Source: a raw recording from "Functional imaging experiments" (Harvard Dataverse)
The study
27 tethered flies, each with one mushroom body output neuron type labelled (MBON03, MBON04 or MBON22), were imaged by two-photon microscopy in five 5-min trials: alone, before, during, and 1 h and 2 h after a second fly entered the arena. Flies were apparently single- or group-housed (inferred from file labels).

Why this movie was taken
It is the first, control trial of one apparently single-housed adult female Drosophila, head-fixed on an air-supported ball, alone, 10 min after mounting. MBON03 (MBON-beta'2mp) neurites express GCaMP6s and tdTomato. Three panels show one field: top, green, GCaMP6s (calcium); middle, GCaMP6s dF/F, black (0 or less) through purple and orange to pale yellow (2 or more), F0 being each pixel's 20th percentile, with dim pixels damped; bottom, magenta, tdTomato, a calcium-insensitive structural marker. Single plane, 0.311 µm/pixel, orientation unknown; 300 frames, 1.00 s apart, 0 to 300.6 s, each averaging 8 raw frames. No timed stimulus; walking is not shown. Rigidly aligned and smoothed; exposed edges are reflection-filled. Focal drift, deformation and bleaching are uncorrected, so changes shared with tdTomato may not be calcium. The authors excluded the first minute because laser onset appeared to affect fluorescence. The recording may be uneventful.

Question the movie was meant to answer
Does the calcium signal in MBON03 neurites change over time while the fly is alone, and if so when, where and independently of tdTomato?

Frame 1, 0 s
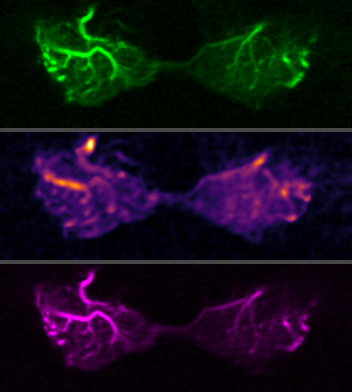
Each MBON03 is a mushroom body output neuron that, from other work, is glutamatergic and collects Kenyon cell input in the β'2 compartment of the horizontal lobe. There is one per hemisphere, and each crosses the midline: its dendrite lies in the opposite β'2 compartment, its main axon runs to neuropil on that far side, and a minor axon stays on its own side (PMC4273437). Dopaminergic neurons innervating the compartment can change the strength of this input, so MBON03 carries a state- and experience-dependent signal downstream. Activating the glutamatergic output neurons, MBON03 among them, drives avoidance (PMC4273436). As the neurons depolarise, calcium entry brightens GCaMP6s, while tdTomato reports only how much neurite lies in the focal plane. This trial asks how calcium behaves in a solitary fly before any social encounter.

The neurites form two fan-shaped arbors, probably one in each hemisphere, joined by a thin process that likely crosses the midline. Because each neuron reaches both sides, either arbor may hold processes of both cells. Thick neurites divide into finer branches, with bouton-like swellings along the lateral margins. One arbor is brighter in both GCaMP6s and tdTomato, pointing to expression or focal depth rather than activity.

GCaMP6s is already modestly above its low reference level across both arbors, with the highest dF/F at the cut-off end of one trunk, along a thick branch of that arbor, and at the other arbor's main trunk. This could be real calcium, but unbleached indicator, laser onset or a slightly different focus would also raise the opening value, and one frame cannot separate them.

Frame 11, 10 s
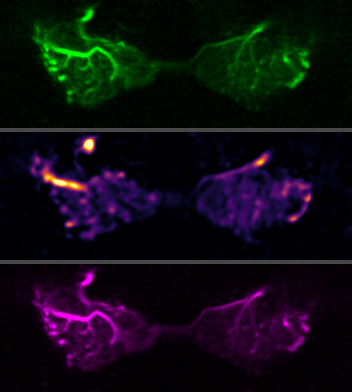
The MBON03 arbors show no discrete calcium event; their diffuse GCaMP6s signal instead settles from its raised opening level. In both arbors and the thin connecting process it is highest in the first 2 s, and by 10 s it has fallen by about 12% in the brighter arbor and 19% in the dimmer one. Diffuse tdTomato changes by no more than about 2% in either arbor over the same seconds, so neither focus nor bleaching of the structural marker accounts for the drop. MBON03 calcium is therefore probably relaxing, either spontaneously or after a response to laser onset. The second is plausible because this fly's other trials also open with raised GCaMP6s that then settles. Fast photochemistry of GCaMP6s alone cannot be ruled out.

The local hot spots do not follow this decline. The thick branch weakens at 2 s, strengthens by 3 to 5 s, dips near 7 s and is strong again at 10 s, roughly opposite to the trunk's shaft. The trunk's cut-off end also stays high while the stretch below it fades. tdTomato in these neurites swings the same way at the same moments, so small brain movements are carrying different neurites through the focal plane, and these swings are not local calcium.

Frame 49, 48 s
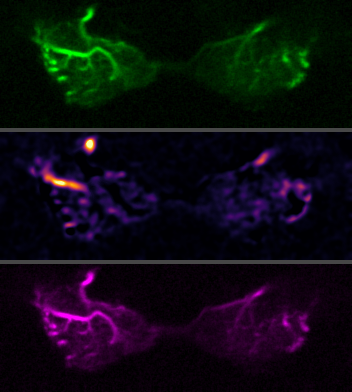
MBON03 calcium stays moderately raised in both arbors until about 46 s and then begins to fall; no strong episode stands out. Relative to tdTomato, the diffuse GCaMP6s signal wavers by roughly 10% from 10 to 44 s, with small crests near 24 and 40 to 44 s in both hemispheres together.

At 23 s dF/F looks raised across the fine neurites and the connecting process, but much of that is focus. tdTomato in the connecting process rises by about 30% with GCaMP6s, and the thick branch and trunk tip dim as they tilt out of the plane. Only a gain of about 5 to 10% remains in the arbors once tdTomato is taken into account, so any calcium increase there is slight.

The decline by 48 s is better evidence for calcium. From 44 to 48 s GCaMP6s falls by 11 to 13% in the fine neurites of both arbors, while diffuse tdTomato falls by only 1 to 3%, so excitatory drive is probably beginning to wane. The thick branch and cut-off trunk tip stay high because this plane cuts through them. All of this falls within the minute the authors excluded.

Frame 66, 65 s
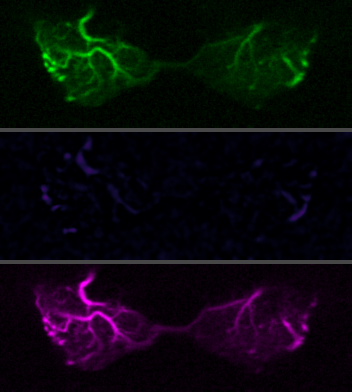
MBON03 calcium probably falls steadily in both arbors here, reaching a low level by about 62 s. From 48 to 65 s diffuse GCaMP6s drops by about 23% in both arbors, while diffuse tdTomato falls by about 5% in the brighter arbor and hardly at all in the dimmer one. Most of the loss comes before 60 s, while the thick branch and trunk tip are still in the same plane. There, too, GCaMP6s declines relative to tdTomato, so the whole cell seems to lose calcium, thick neurites included. A fall spread over some 15 s suggests excitatory drive fading gradually, or a slow recovery from the effect of laser onset, since much of it lies in the excluded minute.

Between 62 and 65 s the brain also moves abruptly. The outer part of the thick branch thins, while the lower trunk, the branches running toward the midline and the connecting process become clearer in both GCaMP6s and tdTomato. Such a matched exchange is focal, probably through brain movement or refocusing, and it is why the strong dF/F of the thick branch and trunk tip disappears so suddenly. That local signal was mainly structural, whereas the weak diffuse signal left at 65 s reflects low calcium.

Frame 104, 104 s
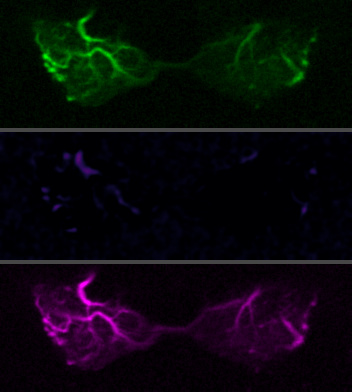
MBON03 calcium is low and steady in both arbors in this stretch, the first after the excluded minute. By 84 to 104 s, dF/F is essentially zero through much of the dimmer arbor and between the thicker branches of the brighter one. GCaMP6s measured against tdTomato in the fine neurites stays within about 3% of a constant level, so the quiet is real rather than neurite drifting out of focus, and weak tonic excitation is the likeliest reason. The slow shared dimming of both markers is small and probably reflects bleaching or drift.

The remaining signal sits at the bend of the brighter arbor's trunk and in its lateral bouton-like swellings, which strengthen and fade several times, some while the thick branch weakens. tdTomato in the same swellings rises and falls with GCaMP6s, so they give no evidence of local calcium entry. The exchange recurs about every 5 s, which points to a slow rhythmic displacement of the brain, perhaps from the fly's own movements, though behaviour is not shown. Calcium staying flat through this rocking shows that such small movements do not by themselves create the diffuse signal.

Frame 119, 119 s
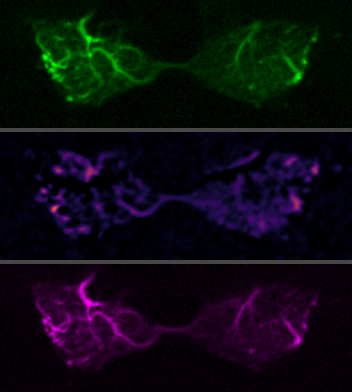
MBON03 probably shows a real calcium rise here, the clearest so far. Both arbors stay near their low reference level until 117 s; by 119 s dF/F has risen through the fine neurites of both and along the connecting process, most evenly in the dimmer arbor. Measured against tdTomato, diffuse GCaMP6s gains about 30 to 40% in both arbors within 2 s, while tdTomato changes by less than 5%, so more neurite in focus cannot explain it. A rise in both hemispheres would fit shared excitation, perhaps Kenyon cell input or a brain-state change. It would also fit activity in a single cell, because each MBON03 has processes on both sides of the midline.

The brain also moves at this moment. In the brighter arbor, the trunk's junction with the thick branch and the loop toward the midline are redrawn in both GCaMP6s and tdTomato, so the local dF/F there is at least partly structural. Movement and calcium arriving together might reflect a bout of behaviour, but walking is not shown.

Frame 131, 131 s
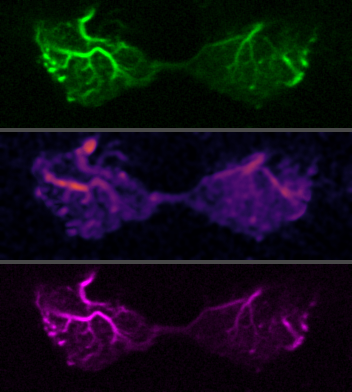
MBON03 calcium stays raised in both arbors after the jump at 119 s, dipping partly before climbing to a higher level. The rise spreads through the brighter arbor by 120 to 123 s, when GCaMP6s relative to tdTomato is about 40 to 50% above its level before 117 s. It eases to about 30% above at 127 s, recovers by 129 s, and by 131 s reaches about 45% in the brighter arbor and 65% in the dimmer one, with the connecting process rising too. One long raised period with fluctuating drive fits better than separate episodes, because calcium never returns to its quiet level between the two crests.

The brain continues to shift between at least two depths, and this provides a useful comparison. At 127 and 131 s tdTomato shows nearly the same neurites, yet diffuse GCaMP6s is far stronger at 131 s without a matching tdTomato gain. That favours calcium entry throughout the arbors, probably from excitatory input or a brain-state change.

The trunk and thick-branch hot spots still switch with focus. Measured against tdTomato, however, both also rise by about 40% or more from their quiet level, so calcium enters the thick neurites along with the fine ones.

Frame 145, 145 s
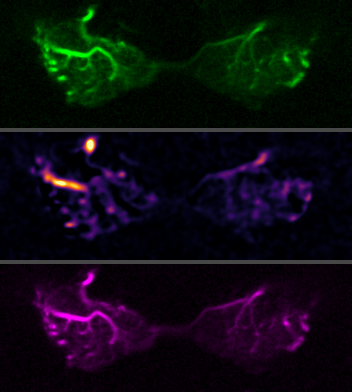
MBON03 calcium probably stays high in both arbors until about 136 s, then declines gradually. At 136 s the brain shifts depth and the thick-branch hot spot weakens, yet diffuse dF/F persists through the fine neurites of both arbors and the connecting process. A signal that outlasts this change of plane supports calcium throughout the arbors.

By 138 s GCaMP6s relative to tdTomato has dropped by about 6% in the brighter arbor and 12% in the dimmer one, and by 145 s by about 12% and 19%. Diffuse tdTomato is level from 138 to 145 s, so this is probably falling excitatory drive with calcium clearance. The patchier look of the brighter arbor at 138 s comes mainly from the change of plane, because its summed GCaMP6s does not fall at that moment. The fading of the connecting process is partly defocus, as its tdTomato also weakens.

The intense dF/F in the thick branch and trunk tip is not good evidence of local calcium entry. Both stand out as the trunk below the tip thins in tdTomato, and both weaken at 143 s as that shaft partly returns. Relative to tdTomato the thick branch declines alongside the fine neurites, even while it looks brightest.

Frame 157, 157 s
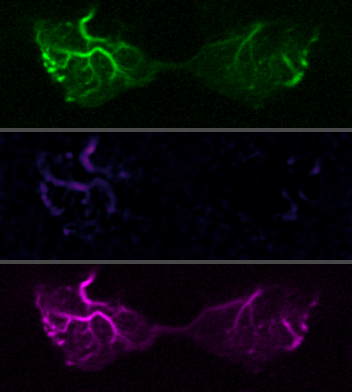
MBON03 calcium probably continues to subside through both arbors, ending the long raised period that began at 119 s. Diffuse dF/F falls gradually from 145 s, first becoming sparse in the dimmer arbor, and by 157 s is near or below the reference level across most of that arbor and the connecting process. Between 145 and 157 s GCaMP6s falls by about 17% in the brighter arbor and 25% in the dimmer one, against 8 to 9% for tdTomato, so defocus or bleaching explains only part of the decline. Counted from 136 s, the fall takes about 13 to 16 s and finishes slightly earlier in the dimmer arbor. That is slower than GCaMP6s usually decays after firing stops, which suggests that excitatory drive wanes gradually.

In the brighter arbor, the thick branch and trunk tip also weaken, but the thick branch thins in tdTomato while the trunk shaft and finer side branches become clearer. The weak dF/F remaining along the shaft, loop and lateral swellings at 157 s is therefore probably mostly structural, not a new local calcium rise.

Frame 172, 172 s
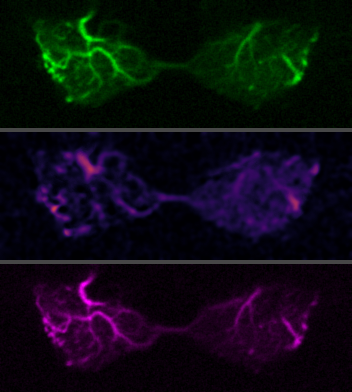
MBON03 calcium probably rises again in both arbors after the low level at 157 s. Diffuse dF/F returns through the fine neurites by 162 s, dips at 167 s, recovers at 169 s and is strongest at 172 s in the dimmer arbor and connecting process. tdTomato shows nearly the same neurites at 162 and 172 s without brightening to match, so calcium entry from renewed drive explains this growth better than focus. The uneven climb suggests fluctuating input rather than one step.

The rise begins during the largest brain displacement so far. At 159 to 160 s the trunk and thick branch almost vanish from both GCaMP6s and tdTomato, replaced by other neurites, and then return. Between those two displaced frames tdTomato is nearly unchanged while diffuse GCaMP6s grows by about 6% in the brighter arbor and 10% in the dimmer one, so calcium is already climbing before the brain comes back. A movement bout might accompany the renewed activity, as suggested at 119 s, but behaviour is unseen. The hot spots, switching from thick branch and trunk tip to the trunk's base by 172 s, still track focal plane and are probably mostly structural.

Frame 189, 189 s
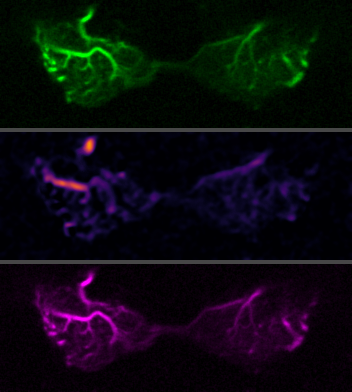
MBON03 calcium probably peaks again in both arbors at about 181 to 185 s, then declines steadily. From 178 to 181 s, with nearly the same neurites in tdTomato, diffuse dF/F strengthens through the fine neurites of both arbors; by 183 s it is at its fullest in the brighter arbor too, continuing the uneven rise that began near 160 s.

The start of the fall is well controlled for focus. At 186 and 189 s tdTomato shows almost the same plane, yet diffuse GCaMP6s relative to tdTomato drops by about 7% in the brighter arbor and 11% in the dimmer one, and in the connecting process as well. From 185 s the ratio has fallen by about 12 and 16% without levelling off. The decline is therefore part-way through rather than complete, which fits waning excitatory drive rather than an abrupt stop.

The thick branch and trunk tip are similarly intense in this plane at 175, 186 and 189 s, and fade when the plane changes. Much of their signal is therefore structural, although relative to tdTomato the thick branch also brightens by about 20% between 178 and 184 s, in step with the fine neurites.

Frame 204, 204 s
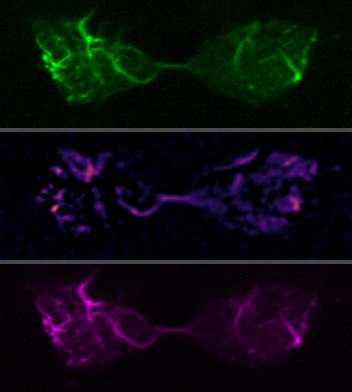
MBON03 calcium keeps falling after its crest in the low 180s, reaches its lowest level around 194 to 195 s, and then rises again in both arbors from 196 s. tdTomato shows nearly the same neurites from 189 to 194 s, so the decline fits weakening excitatory drive rather than loss of focus. Counted from 185 s it takes 8 to 9 s.

The new rise is modest and easily missed because the plane changes with it. At 197 s tdTomato softens in both arbors, most in the connecting process, yet diffuse GCaMP6s is already above its 195 s value; by 198 s it is about 20% higher in the brighter arbor and 17% higher in the dimmer one, with tdTomato little changed from 195 s. Calcium then stays raised to 203 s, when the dimmer arbor strengthens further. The thick branch and trunk tip fade at 197 s and recover by 199 s, largely with focus.

At 204 s the brain moves abruptly to another depth, bringing the midline loop, connecting process and different branches into focus in both markers. The patchy dF/F drawn there is partly structural, but GCaMP6s remains high relative to tdTomato in both arbors, so calcium was raised before this displacement and is still raised during it.

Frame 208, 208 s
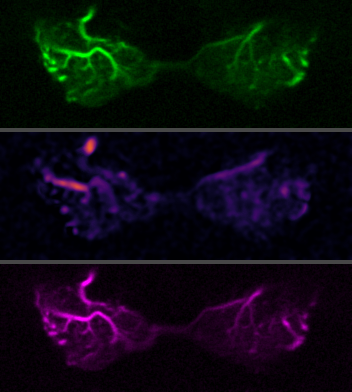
MBON03 calcium probably stays raised in both arbors through the displacement that began at 204 s, with a partial dip, instead of appearing only when the brain comes back. From 204 to 206 s the brain stays at the displaced depth. Dimmer-arbor GCaMP6s fades by about 13%, against about 4% for tdTomato, while in the brighter arbor the two weaken together. Against the similar displaced view at 159 s, when calcium was only starting to rise, arbor tdTomato at 205 s is equal but GCaMP6s is 10 to 18% higher, and it is some 60% higher in the connecting process against 15% for tdTomato. The displaced plane is therefore not hiding a silent neuron.

By 207 s the usual trunk and branches return in both markers, and diffuse dF/F is even through both arbors and the connecting process, with the dimmer arbor recovering by about 9% relative to tdTomato. At 208 s it eases slightly. Movement is thus not needed to start this rise, which preceded it, although arousal could still sustain both.

The thick branch and trunk tip brighten at 208 s as their tdTomato sharpens, so these hot spots again follow focus.

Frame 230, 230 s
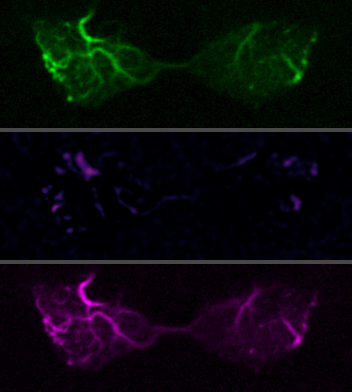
MBON03 calcium probably passes through another brief bilateral episode, then falls back toward its low reference level. The raised signal of 207 to 208 s subsides by about 213 s with nearly the same neurites in tdTomato, which supports it being at least partly calcium. Diffuse dF/F returns by 215 s, first in the dimmer arbor, and peaks near 217 s through the fine neurites of both arbors. From 213 to 217 s GCaMP6s gains about 22% in the brighter arbor and 37% in the dimmer one, while tdTomato gains 2 to 5%. It is already waning at 219 s, most of the rise is gone by 223 s, and the decline continues to about 227 s, so excitatory drive rises over roughly 4 s and fades over roughly 8 s.

At 226 s the thick branch and trunk tip are intense while much of the diffuse signal is gone, which shows how strongly these spots depend on focus. By 230 s the brain has shifted, bringing the midline loop and trunk base into focus. This plane resembles that at 215 s, yet diffuse dF/F is now nearly absent, so low calcium is likely, though the planes do not match exactly.

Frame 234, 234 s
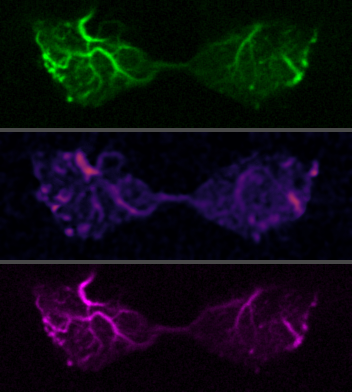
MBON03 calcium very probably rises in both arbors together, one of the best-controlled increases so far. Diffuse dF/F stays near reference from 230 to 232 s, appears by 233 s through the fine neurites of both arbors and faintly in the connecting process, and strengthens in all three by 234 s. GCaMP6s grows by about 33% in the brighter arbor and 35% in the dimmer one between 232 and 234 s, while tdTomato brightens by only about 2 to 3%, so focus cannot easily explain the gain. A small shift at 231 to 232 s makes the exact onset less certain, but most of the rise takes no more than 2 s. Renewed excitatory drive reaching both hemispheres is the likeliest cause, and the lack of a large displacement suggests that strong brain movement is not required.

The bend at the brighter arbor's trunk base and the dimmer arbor's thick lateral neurite also intensify. Focus sets their raised starting level, but the added signal is probably calcium, so these hot spots are not purely structural.

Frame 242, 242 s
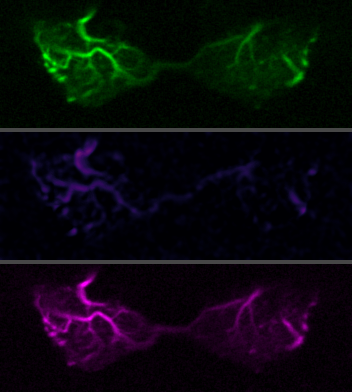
MBON03 calcium very probably falls in both arbors, closing the episode that began at 233 s, and the dimmer arbor falls first. Diffuse GCaMP6s is strongest at about 235 to 236 s. Relative to tdTomato, the dimmer arbor then loses more than half of its rise by 238 s and is near its low level at 239 s, whereas the brighter arbor reaches its half-way point near 240 s and is still declining at 242 s. tdTomato shows nearly the same neurites at 242 s, so defocus cannot easily explain the loss. The quick fall on one side suits excitatory drive stopping fast, followed by calcium clearance and GCaMP6s decay.

The lag of about 2 s appears in every part of both arbors, so it is probably not a local focal effect. The two sides might lose drive at different times, or clear calcium at different rates. At 237 s itself a brief focal shift exaggerates the contrast: the brighter arbor's thick branch and trunk tip flare as the dimmer arbor's tdTomato dips slightly.

The faint dF/F left at 242 s follows thick neurites prominent in tdTomato, so it is mostly structural, with some residual calcium in the brighter arbor. The dimmer arbor's lateral neurite weakens with the diffuse signal, supporting a calcium contribution there at 234 s.

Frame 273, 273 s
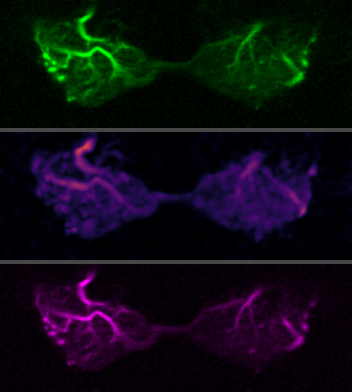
MBON03 calcium very probably jumps in both arbors at 256 to 257 s, stays raised with a partial dip, and strengthens again by 273 s. It is low from 245 to 255 s, suggesting weak drive. Between 255 and 257 s diffuse GCaMP6s gains about 34% in the brighter arbor and 57% in the dimmer one, against 6 to 9% for tdTomato, and the connecting process brightens as well. The jump starts as the brain is displaced at 256 s, when the trunk and thick branch blur and the midline loop sharpens in both markers. By 258 s the usual neurites are back and the diffuse signal remains, so it is not a product of the unusual plane.

Relative to tdTomato the signal holds to about 266 s, sags by roughly 5 to 10% at 268 s without returning to its quiet level, then recovers. By 273 s it fills the fine neurites of both hemispheres, and GCaMP6s exceeds its 242 s value by 26 to 47%, with tdTomato only 3 to 6% brighter in nearly the same neurites. Sustained, fluctuating excitatory input explains this far better than focus.

The trunk tip and thick branch also brighten relative to tdTomato, so they share the calcium rise, although focus sets most of their contrast. The strengthening at 273 s needs no large displacement, so activity and movement are not tightly locked.

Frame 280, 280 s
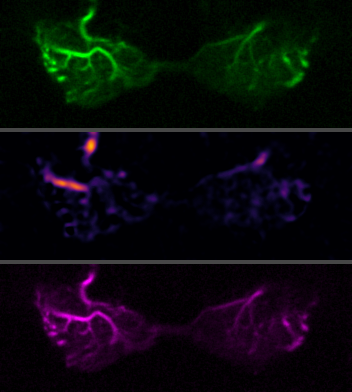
MBON03 calcium very probably stays high in both arbors until about 277 to 278 s, then starts to fall and is partly down by 280 s. Small depth shifts interrupt the look of this plateau: at 275 s the thick branch and trunk tip flare and diffuse dF/F appears to dip. GCaMP6s relative to tdTomato nevertheless stays almost constant from 273 to 277 s, so calcium itself is steady.

Between 277 and 280 s diffuse GCaMP6s drops by about 18 to 20% in both arbors, while tdTomato drops by 5 to 8%, so the fall is partly slight defocus but mainly calcium. The connecting process loses more because its tdTomato also fades by about a fifth. The level reached is lower than the plateau but still above the quiet level of 245 to 255 s, so excitatory drive is probably declining quickly rather than already absent.

At 280 s the thick branch and trunk tip remain intense as the diffuse signal weakens, because this plane cuts through them. Relative to tdTomato they have fallen too, so there is no sign of sustained calcium confined to these neurites.

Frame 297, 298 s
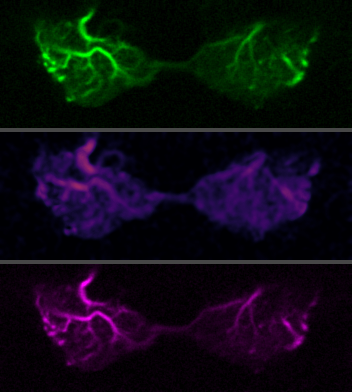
MBON03 calcium probably rises in both arbors twice more, from about 286 to 290 s and more strongly at 298 s, with a partial fall between. It continues to sink after 280 s and is lowest near 285 s. By 287 s diffuse dF/F has strengthened in both arbors and the connecting process, and relative to tdTomato the signal peaks near 289 s.

At 290 s a depth shift makes the thick branch and trunk tip flare and the fine neurites look sparse, but diffuse GCaMP6s is still high relative to tdTomato. Calcium therefore outlasts the apparent fading and falls over the next 3 to 4 s, to a low near 294 to 296 s. The intensity of the thick branch and trunk tip through these seconds again mostly reports focus.

Between 295 and 298 s GCaMP6s gains about 19% in the brighter arbor and 34% in the dimmer one, with diffuse tdTomato changing by no more than about 2%. The trunk's shaft and the connecting process also come into clearer focus, so dF/F along those neurites is partly structural. The diffuse gain favours calcium entry from renewed input, and it exceeds the 287 s level. Movement or arousal might accompany these episodes, but neither is shown, and the last one has not yet visibly subsided.

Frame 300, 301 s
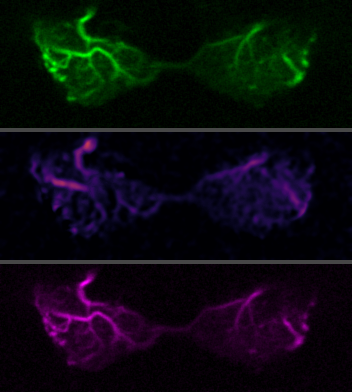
MBON03 calcium is still raised in both arbors as the trial ends and has only begun to fall. From 298 to 301 s diffuse GCaMP6s drops by about 9 to 10% in both arbors, against 2 to 3% for tdTomato. This favours slightly waning drive and calcium clearance, though a softer midline and rearranged fine branches mean that focus contributes to the weaker look of the brighter arbor and connecting process. How long this rise would have lasted cannot be seen. At 300 s the thick branch and trunk tip flare while the trunk shaft thins in tdTomato, then weaken at 301 s as it returns, so this flare is mostly structural.

Over the trial, the solitary fly's MBON03 neurons probably show irregular bilateral calcium rises lasting seconds to tens of seconds, after a quiet stretch from about 65 to 117 s. The abrupt onsets near 119, 233, 257 and 298 s are among the best supported, each largely complete within about 2 s. Convincing activity confined to one neurite is not seen. The source of the drive remains unknown, and because each MBON03 reaches both hemispheres, a bilateral rise does not show whether one cell or both were active.

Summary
MBON03 neurons are known from other work to collect Kenyon cell input in the β'2 compartment, where dopamine can adjust its strength, and to send glutamatergic output; activating them with related glutamatergic output neurons drives avoidance (PMC4273436). Each has its dendrite across the midline from its cell body and axons on both sides (PMC4273437). Excitation should raise calcium and brighten GCaMP6s; tdTomato shows which neurites are in focus.

Both arbors began with raised GCaMP6s, which eased over the first 10 s, held until about 46 s and fell to a low level by about 62 s, mostly within the excluded first minute. Calcium was then low and steady to 117 s. After that it rose irregularly in both arbors: at 119 s (raised to 136 s with a partial dip at 127 s, low by about 152 s), from 160 s with a crest near 181 to 185 s (low at 195 s), 197 to 208 s, near 217 s, 233 to 236 s, 257 to 278 s with a dip at 268 s, 286 to 290 s, and 298 s to the end, when it was only beginning to fall. These rises involved the fine and thick neurites of both arbors and usually the connecting process. Brain movement repeatedly exchanged neurites in the plane, producing much of the contrast in the thick branch and trunk tip.

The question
Largely answered for this one plane. MBON03 calcium very probably changes over time in the solitary fly, across both arbors together and independently of tdTomato. In the fine neurites, GCaMP6s relative to tdTomato stayed within about 3% of a constant level from 70 to 117 s despite rocking of the plane, then rose by 30 to 40% in 2 s at 119 s. Comparable rises came at 233, 257 and 298 s, with tdTomato changing by less than 10%. After the first minute, diffuse GCaMP6s and tdTomato were almost uncorrelated, whereas in the thick branch and trunk tip they moved together (correlations above 0.9).

Activity confined to one neurite is not shown. tdTomato lost about a quarter to a third of its diffuse signal over the trial, so slow trends in the ratio, including higher late minima, are uncertain. The opening signal remains unresolved: this fly's four other trials also open high, as a laser-onset effect would predict. Behaviour is not shown, so the cause of each rise is unknown.

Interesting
1. The arbors' GCaMP6s-to-tdTomato ratios correlate at 0.95, with no lag resolved at 1 s for most changes. This could mean common input to two cells, or single cells whose processes span both hemispheres. An exception is the fall after 236 s, when the dimmer arbor leads by about 2 s. Confidence in the synchrony is high, in its cause low. Faster volumetric imaging, single-neuron labelling and silencing of one side would test it.

2. Two of the three large brain displacements (159 to 160 s and 256 s) come with a calcium rise, but the rise around 204 s began about 7 s before its displacement, and those at 233 and 298 s have no large one. Arousal or movement might engage MBON03 without being required. Confidence is low. Simultaneous ball, proboscis and abdomen recording with depth correction would test it.

3. Several rises are complete in about 2 s, while falls range from 3 to 5 s (after 278 and 290 s) through about 8 s (after 185 and 217 s) to 13 to 16 s (after 136 s). Excitatory drive may switch on abruptly but end at different rates. Confidence is moderate for the range, low for the cause, since dopamine, synaptic fatigue or calcium clearance could set it. Voltage imaging alongside Kenyon cell or dopaminergic neuron recording and silencing could test this.

